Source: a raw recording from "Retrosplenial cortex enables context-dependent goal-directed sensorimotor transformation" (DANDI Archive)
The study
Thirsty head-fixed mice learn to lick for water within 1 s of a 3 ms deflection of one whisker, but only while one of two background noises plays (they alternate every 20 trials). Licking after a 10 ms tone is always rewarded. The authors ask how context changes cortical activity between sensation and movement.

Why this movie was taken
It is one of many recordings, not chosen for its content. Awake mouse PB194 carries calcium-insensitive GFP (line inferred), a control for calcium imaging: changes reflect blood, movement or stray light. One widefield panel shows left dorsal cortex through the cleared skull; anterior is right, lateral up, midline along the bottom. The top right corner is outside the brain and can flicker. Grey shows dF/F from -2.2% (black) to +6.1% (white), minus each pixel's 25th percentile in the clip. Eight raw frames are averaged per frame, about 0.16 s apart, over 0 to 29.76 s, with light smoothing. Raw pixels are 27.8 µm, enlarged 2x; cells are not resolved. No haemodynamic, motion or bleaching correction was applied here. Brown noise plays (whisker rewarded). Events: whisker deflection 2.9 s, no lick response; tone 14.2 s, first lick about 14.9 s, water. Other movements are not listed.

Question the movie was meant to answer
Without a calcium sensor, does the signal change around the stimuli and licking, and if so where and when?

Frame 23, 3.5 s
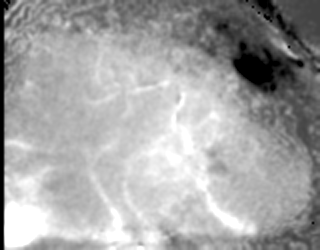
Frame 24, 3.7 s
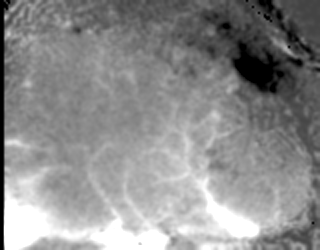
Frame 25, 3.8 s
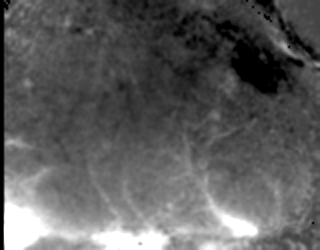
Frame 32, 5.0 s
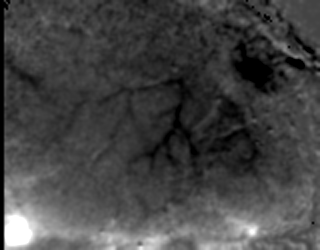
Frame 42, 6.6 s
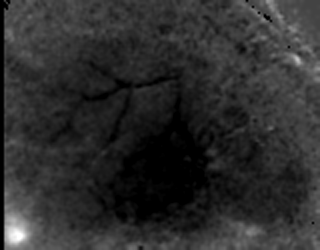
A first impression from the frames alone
Probable midline veins lose blood about 1 s before arteries dilate, after both stimuli. Frames show: midline vessels brighten by 3.2 s and a dark tree appears at 4.0 s after the whisker deflection. After the tone they brighten at 14.4 s, before the first lick, and the territory darkens clearly at 15.5 s, with a dark tree by 16.0 s. The two sets differ in branching direction, with bright branches converging on the midline and dark ones joining laterally. Established: GFP cannot report calcium, and haemoglobin absorption dims it. Inference: body movement or posture squeezes blood from bridging veins before arterial relaxation, possibly making room for inflow. The episodes at 9.8 and 21.9 s empty veins without a clear dilation, so emptying is not sufficient. Two stimuli in one trial cannot prove the order is causal.

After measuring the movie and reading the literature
Midline brain veins pale before arteries swell
In 8 of 8 touch or tone events in three awake mice carrying plain GFP, vessels that look like midline veins brightened, as if losing blood, 0.15 to 1.2 s before probable arteries darkened, as if filling.

No body video, pressure, second wavelength or raw baseline was available, so what follows shows an order of vessel signals, not its cause.

GFP does not sense calcium, so vessel-shaped brightening most simply means less absorbing blood and darkening more (established). In the main movie the midline-converging vessels brighten from 3.04 s after the flick and from 14.40 s after the tone, before the lick; the laterally joined tree darkens from 3.84 s and about 15 s.

My first masks were partly circular, because artery pixels had been chosen for little early change. I rebuilt them from the mouse's other events, with no such constraint. Probable veins still led in 8 of 8 stimulus events in three GFP mice, by 0.15 to 1.2 s. Two PB191 leads are a single frame. Four of five episodes away from stimuli had the same order. The same mouse's second session is only partial, and the two GCaMP movies gave 0 of 5 vein steps, though calcium masks them.

Could processing or motion make this? Subtracting a fixed percentile cannot reorder events. Averaging 8 or 15 raw frames blurs timing by about one frame, enough to matter for the two shortest leads. Display clipping hides the posterior midline peak. Clips were not chosen for content, but few events were sampled. Motion is present: edges emboss, and a lateral patch changes in the same frame. Raw artery pixels also brighten early in 6 of 8 events, with the whole field. Local artery contrast nevertheless changes little (-0.16 to +0.19) while vein contrast rises (+0.41 to +1.20), which argues against uniform defocus but not against a local focus change near the midline.

Vein steps followed 9 of 11 GFP stimuli at 3 and 4 MAD, but 3 of 11 at 5 MAD and none at 6 MAD. Onset came before, or without, licking in 7 of 8 events. A stimulus-evoked movement squeezing veins is my preferred cause (inference). That emptying makes room for inflow is weakly supported: two PB193 events with equal venous change had arterial minima of -0.29 and -1.16.

The passages of the source paper read do not describe this. Eyre et al. report the same vein-first order at walking onset, so the phenomenon is known. What is left is the rapid response to a light cue without required licking, a caution for uncorrected midline signals in these GFP mice. Deciding it needs movement-aligned averages over many trials with two-wavelength imaging.

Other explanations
1) Focus or axial shift, strongest near the midline. For: edge patch and embossing at the same time; early brightening of the whole field and raw arteries in 6 of 8 events. Against: held-out artery contrast hardly changes while vein contrast rises, and the two vessel sets interleave in PB193 and PB191. A local focus effect is not excluded. About 15% as the main cause.
2) Lateral motion alone. For: visible embossing. Against: mainly symmetric profiles and brightening lasting over 1 s. About 3%.
3) Active constriction of veins or dura. For: proposed in the literature. Against: switching within one or two frames (frames 66-69). About 10%.
4) Blood oxygenation or flow change rather than volume. Not separable at one wavelength. About 5%.
5) Licking as trigger. Against: 7 of 8 events start before a lick or without one; 1 coincides. Licking may prolong it. Under 5%.

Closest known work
Nearest, PMC11931294 (Eyre et al. 2025, opened in passages): 2D optical imaging spectroscopy in awake mice; at locomotion onset total haemoglobin falls in the large draining vein of the sagittal sinus before it rises in whisker-region vessels. Same: vein class, direction, order, and the 'making space' idea. Differs: spontaneous walking there, sensory cues in a licking task here; they argue against startle in their data.
PMC4181491 (Gao and Drew 2014 abstract, opened): most dural vessels constrict and pial vessels dilate in locomotion. Differs: diameters; no midline lead.
PMC12119086 (opened in passages): GFP signals at locomotion and visual stimuli tied to vessel size; sagittal sinus suspected near the midline. Differs: no vein-first order in the passages read.
Left as new: short latency to a whisker flick or tone, before or without licking. Not found in the open-access searches, which do not cover all literature.

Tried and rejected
Masks in checks were partly circular (artery pixels chosen for little early change) and were replaced by held-out masks in a check. The 9.8 and 21.9 s episodes were said to lack dilation; small dips follow. A constant 1 s lead is rejected: 0.15 to 1.2 s. Of five vein episodes away from stimuli, four showed the same order; the PB193 one at 16.4 s was a brief vein brightening with no arterial dip. The step detector missed the gradual PB193 rise at 2.9 s and the rec_16214254 tone, and fails at high thresholds. Main-movie regions placed on other mice were only a first look, and are still used for rec_16214254 and the GCaMP counts. No-stimulus trials gave 0 of 3 vein steps, two of them in GCaMP mice.

